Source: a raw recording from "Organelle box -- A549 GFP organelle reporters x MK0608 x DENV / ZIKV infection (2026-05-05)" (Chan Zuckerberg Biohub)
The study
Live A549 human lung adenocarcinoma cells, each well with one GFP organelle marker (SEC61B, TOMM20 or G3BP1) and one mCherry virus reporter, are imaged in 3D with or without dengue or Zika virus, and with the replication inhibitor MK-0608 or its solvent DMSO.

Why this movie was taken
It is one of 10 fields of Zika-infected, DMSO-treated cells with GFP-G3BP1, a marker for stress granules. Uninfected wells with DMSO or MK-0608 are the comparisons with this marker. Top left: GFP-G3BP1 (maximum projection, perhaps not the cells' whole depth). Top right: label-free phase, one plane. Bottom left: mCherry pAL17, the Zika translocation sensor; from general knowledge, such sensors are anchored in the endoplasmic reticulum and enter the nucleus once cut by the viral protease. Bottom right: merge, GFP green, mCherry magenta. Spinning-disk confocal, 0.353 µm per pixel, gamma 0.7, fixed contrast; bright parts can saturate. Four frames, at 0, 6, 12 and 18 h after the first; filming began a few hours after virus was added (exact time and dose not given). Cells can move, divide or detach unseen between frames. Bleaching, drift and focus are uncorrected.

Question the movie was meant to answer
Do the distributions of G3BP1 and the virus sensor, and the cells' appearance, change over 18 h, and in which cells?

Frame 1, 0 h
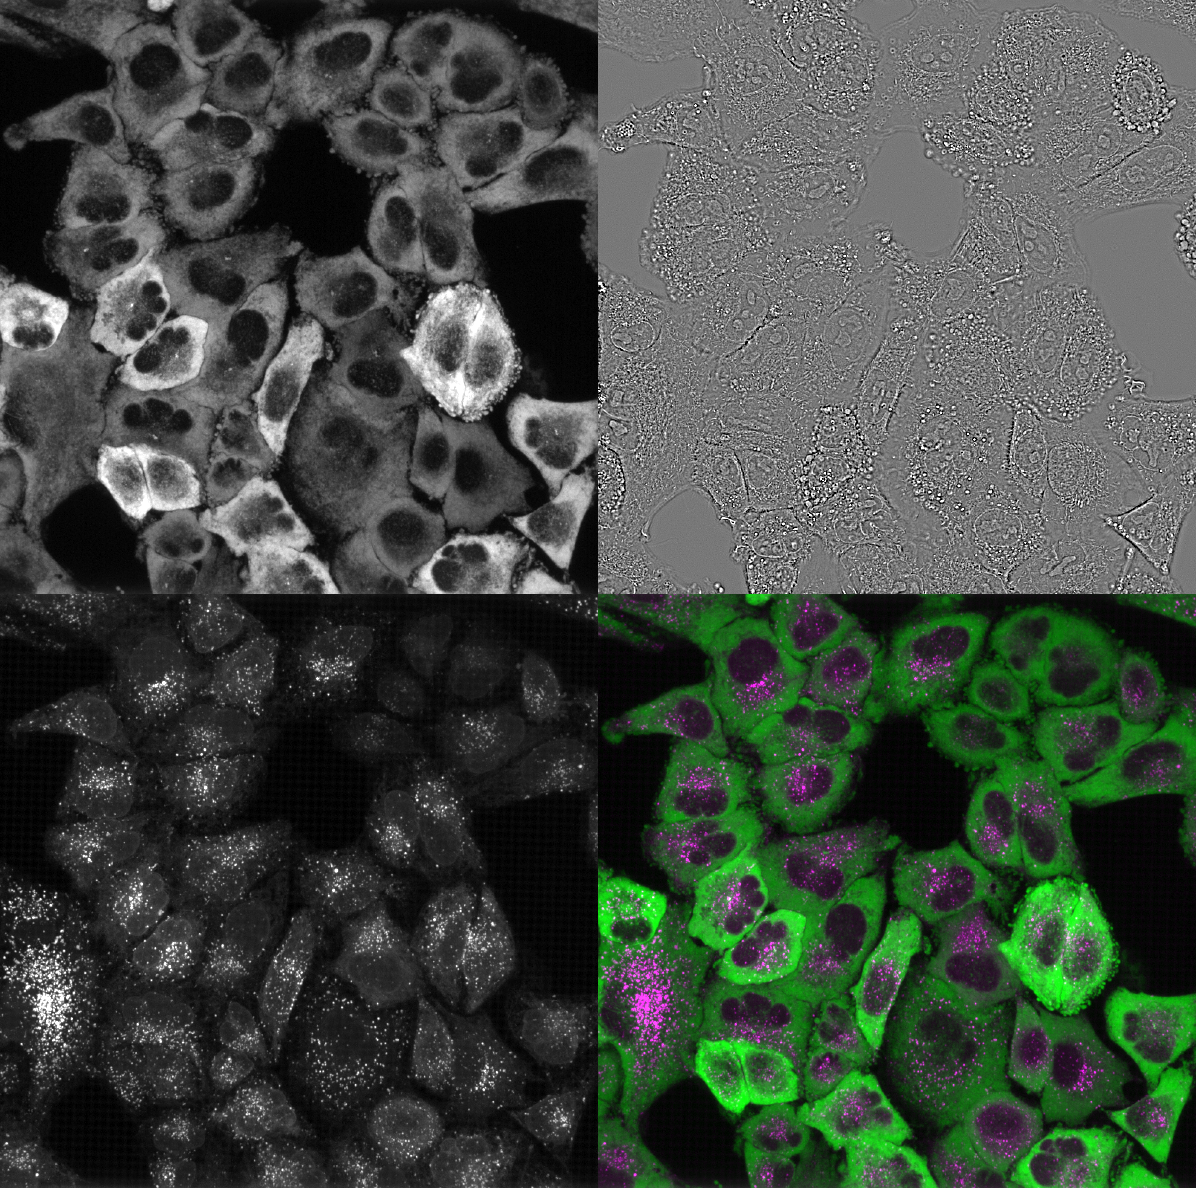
These A549 lung epithelial cells carry two readouts of Zika infection. G3BP1 is a cytosolic RNA-binding protein, normally dispersed; when stress kinases such as PKR stall translation, it condenses with untranslated mRNA into stress granules. From other work, Zika RNA can trigger this pathway, yet the virus often suppresses granule assembly and uses G3BP1 itself. Zika translates and replicates its genome on ER membranes, where its NS2B-NS3 protease should cut the sensor and free mCherry to enter the nucleus. DMSO leaves replication unblocked, so the movie can show which cells reach that stage and whether G3BP1 condenses.

At this point most cells look unstressed: G3BP1 fills the cytoplasm smoothly and is largely excluded from the nuclei, many of them lobed. A few cells hold small G3BP1 specks, but none has a clear crop of stress granules. Brightness differs strongly between neighbours, probably through unequal reporter expression. The sensor lies in a faint cytoplasmic haze and bright, mostly juxtanuclear puncta, perhaps mCherry accumulating in lysosomes. Nuclei carry only weak sensor signal, so no cell shows convincing cleavage. Infection may already be under way below detection. Most cells are spread and attached, though some are heavily granular or have beaded margins.

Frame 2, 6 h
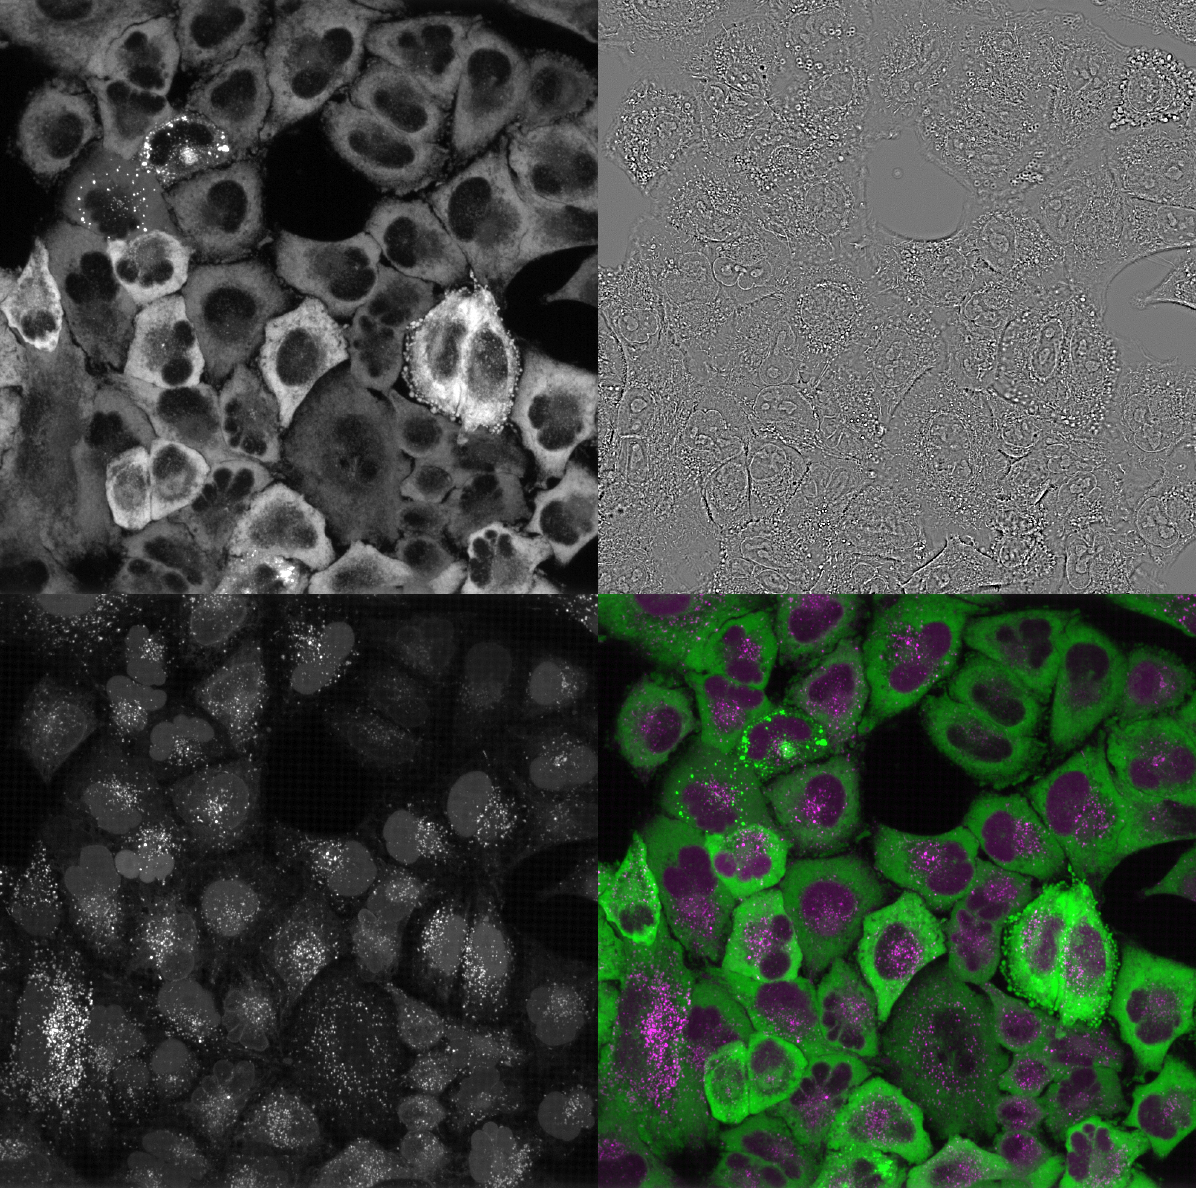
Zika has probably reached active viral protein production in about half of these cells. The sensor now fills their nuclei smoothly, including lobed ones, and across the field nuclear signal has risen while the cytoplasmic haze has fallen by roughly a fifth. This fits NS2B-NS3 cutting it from the ER and freeing mCherry to enter the nucleus; uninfected wells filmed alongside show no such filling, which argues against simple reporter leakage. The puncta persist, so they probably hold a separate mCherry pool. The very large cell and some dim-sensor cells near the gap show little nuclear signal, from later or no infection or low reporter expression.

G3BP1 condenses in only a few cells. One carries scattered small foci amid remaining diffuse protein; its neighbour has larger clumps at the periphery and beside the nucleus, with depleted cytoplasm between. A third is clumped at the field edge. The first two have sensor-filled nuclei, suggesting stress granules in infected cells, perhaps PKR-driven. Most sensor-positive cells, among them the bright pair, keep G3BP1 dispersed, consistent with viral suppression, but granules could also have come and gone between frames. The layer remains attached, without widespread cell death.

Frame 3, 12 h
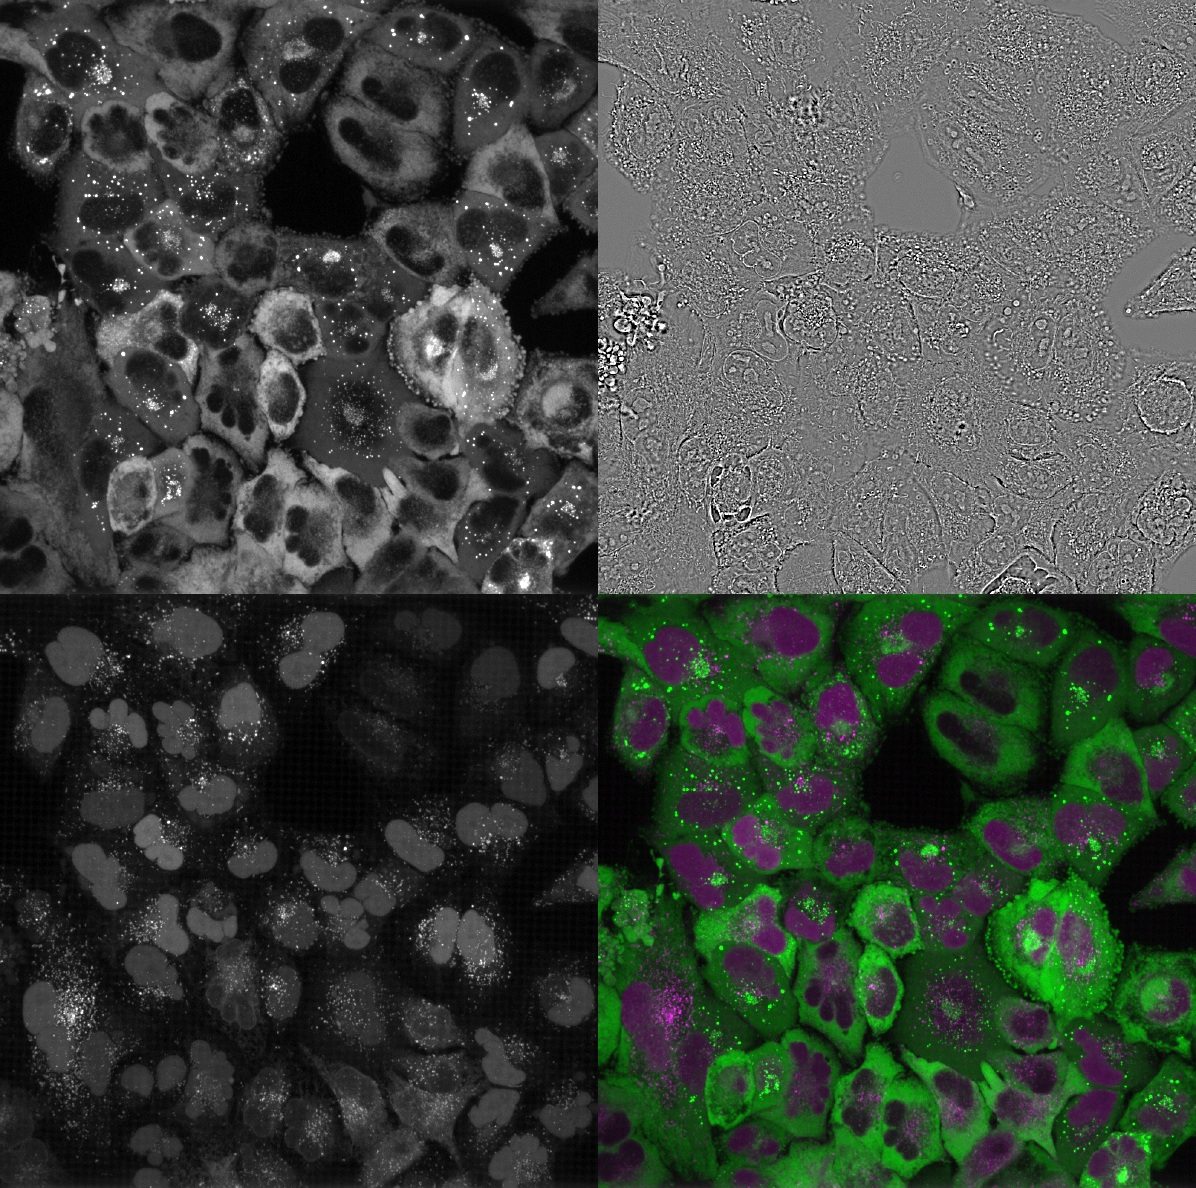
G3BP1 now condenses in many cells, more than half of those in view, so the restraint I read as viral suppression at 6 h was at best a delay. Small round foci scatter through the cytoplasm, often with a denser juxtanuclear cluster, while the remaining diffuse G3BP1 is often dim. Single cells now show an order: both members of the bright pair had sensor-filled nuclei and smooth G3BP1 at 6 h, and carry foci only now, so detectable NS2B-NS3 cleavage came first. The very large cell gained both in this interval, moderately filled nuclei and fine perinuclear foci. By contrast, the pair beside the gap and a lobed cell with sensor-poor nuclei keep G3BP1 smooth. Some sensor-filled cells do too, so cleavage alone does not predict condensation.

Probably viral double-stranded RNA has accumulated until its sensors respond. PKR could be stalling translation and building stress granules, but the small, round foci fit RNase L-dependent bodies at least as well: in A549 cells with intact RNase L, synthetic double-stranded RNA produced only these G3BP1-containing bodies, and canonical stress granules appeared when RNase L was missing (PMC7008361). This marker cannot separate them. Juxtanuclear clusters may lie near replication membranes, a guess. At the field's edge two neighbouring cells are blebbing, probably dying, but most remain attached.

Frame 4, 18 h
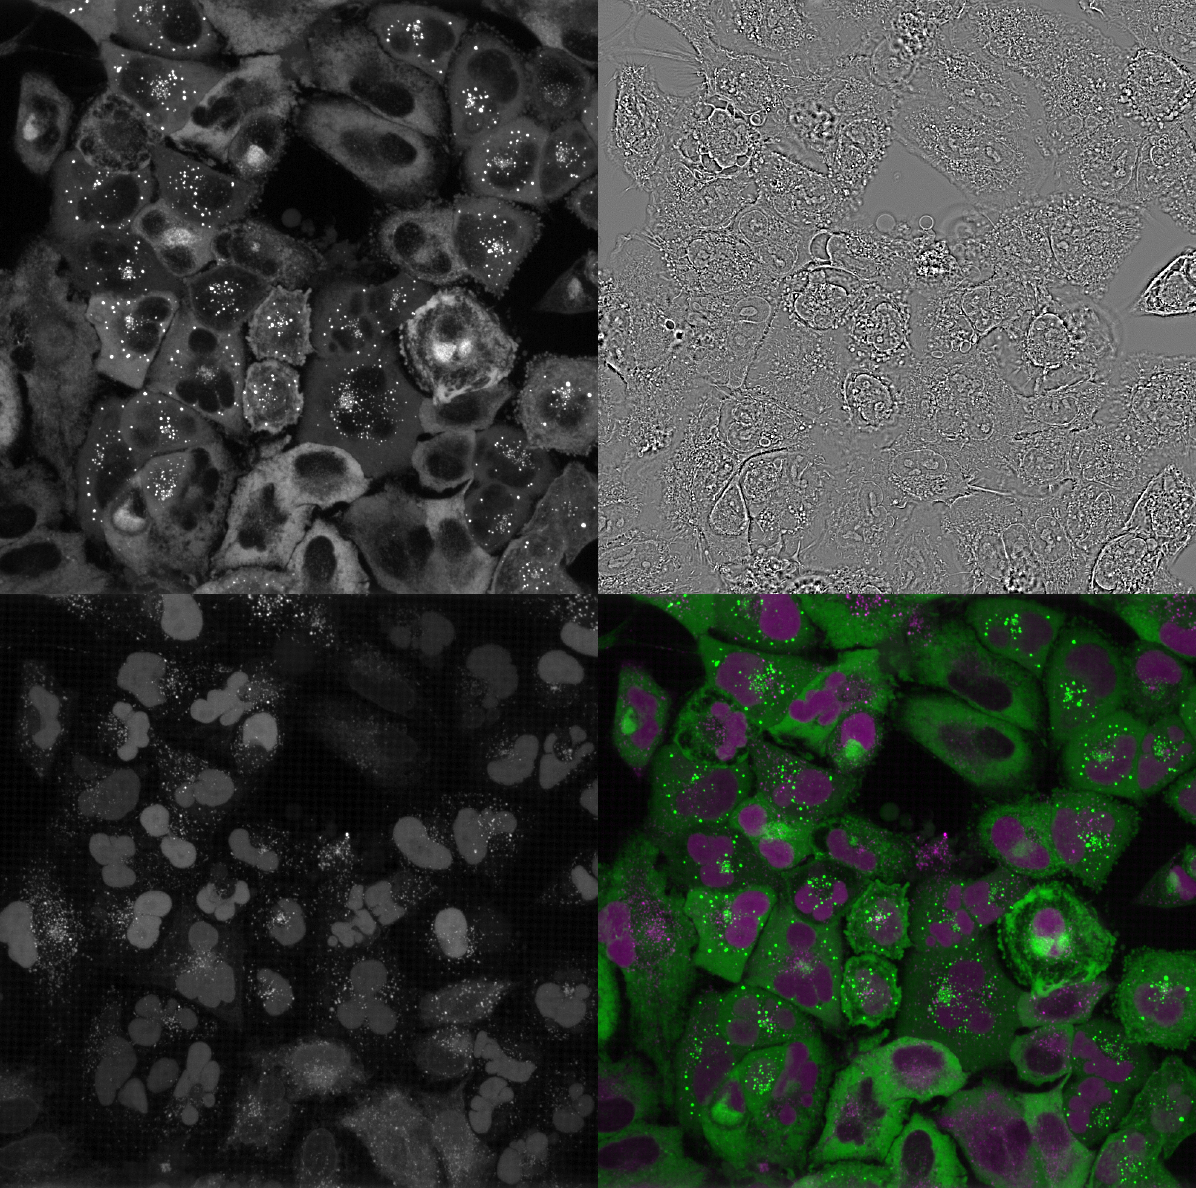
Zika's cytosolic response is near a plateau: late cells still join, but about as many cells carry foci as at 12 h, because others have died or changed form. The late cells again put cleavage first or together with condensation. Two compact, G3BP1-bright cells beside the very large cell had sensor-filled nuclei and smooth G3BP1 at 12 h; they now have foci and have rounded up. What is probably the lobed cell that was sensor-poor and smooth at 12 h now has sensor-filled nuclei and G3BP1 foci. The very large cell's foci are coarser and its nuclei clearly sensor-filled. The pair by the gap, and several lower cells with cytoplasmic sensor, keep G3BP1 smooth, so they probably lag or escaped infection.

Many cells that had foci still have them, consistent with sustained translational stress or RNase L activity, though cycling between frames would go unseen. Others hold a dense juxtanuclear G3BP1 mass with few scattered foci, perhaps cytoplasm crowded by remodelled membranes. Diffuse G3BP1 has dimmed further, beyond the slight fall in uninfected wells, so bleaching alone does not explain it.

Some responding cells have probably died. Near the gap, a cell with a G3BP1 clump and sensor-filled nucleus at 12 h is now a shrunken granular remnant that keeps sensor puncta but has lost G3BP1 and nuclear sensor, suggesting membrane rupture. One bright-pair member has lost its nuclear sensor and is no longer recognisable, and the edge cells that were blebbing are gone. Most cells remain attached.

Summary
Zika copies its genome on ER membranes in these A549 cells, where its NS2B-NS3 protease should free the sensor's mCherry to enter nuclei. At 0 h nuclei held only weak sensor and G3BP1 was almost everywhere smooth, so neither cleavage nor stress was convincing. By 6 h sensor filled about half the nuclei, but G3BP1 had condensed in only about three cells. By 12 h more than half the cells carried G3BP1 foci; by 18 h late cells had joined while others died or changed form, so the number hardly rose. Cleavage became visible before condensation across the population and in single cells: the bright pair had filled nuclei at 6 h and foci only at 12 h, and two compact cells did the same one frame later. Cells that gained both within one interval, such as the very large cell, leave the order open. Probably viral double-stranded RNA builds up until its sensors act, through PKR and stress granules or through RNase L-dependent bodies, which the small round foci fit at least as well (PMC7008361). A few cells blebbed, ruptured or shrank to remnants, some after condensing G3BP1, but most stayed attached.

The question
Largely answered. Both distributions change: sensor starts filling nuclei between 0 and 6 h and its nuclear contrast keeps growing to 18 h, while G3BP1 condenses mainly between 6 and 12 h and then roughly plateaus. Foci occur mostly in sensor-filled cells, while several lower cells with cytoplasmic sensor stay smooth at 18 h. The pair beside the gap also stays smooth, but its dim sensor makes its infection status unreadable. Some sensor-filled cells lack foci, so the link is not absolute. Cell appearance changes in a minority: edge cells bleb at 12 h, and several cells round up or leave remnants at 18 h. Uninfected fields with DMSO or MK-0608, filmed alongside, showed neither nuclear filling nor G3BP1 foci beyond tiny specks over the same 18 h, so both changes depend on infection. Without an infected MK-0608 well, the need for replication, granule identity and dynamics between frames remain open.

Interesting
1. Several cells concentrate G3BP1 in a dense juxtanuclear mass, from 12 h and more clearly at 18 h, some beside an indented nucleus. Zika gathers ER into perinuclear replication compartments in other cells (PMC10754076), but whether G3BP1 enters them is disputed: found in replication complexes in one study (PMC6613768), not enriched in replication organelles in A549 infections in another (PMC10830107). The mass is clear and absent from uninfected fields; its identity is a guess. Test: stain double-stranded RNA, NS3 and ER, with electron microscopy of the same cells.

2. G3BP1 signal falls by about 40% over 18 h here, against 9–16% in uninfected fields, and looks dimmest in many foci-bearing cells while several smooth neighbours stay bright. Bleaching alone cannot explain this; reduced synthesis after translation arrest, leakage from dying cells or condensation could. Sure of the excess loss, unsure of the cause. Test: track total GFP per cell in 3D, alongside puromycin labelling of translation and a stable control protein.

3. Many nuclei are multilobed already at 0 h, before convincing cleavage, and such cells later both respond and lag. Uninfected wells hold many lobed nuclei too, so this is a trait of the line or its culture, such as past division errors, rather than a viral effect. Sure it does not need virus, unsure of the cause. Test: follow divisions of uninfected cells with a chromatin and lamin label.

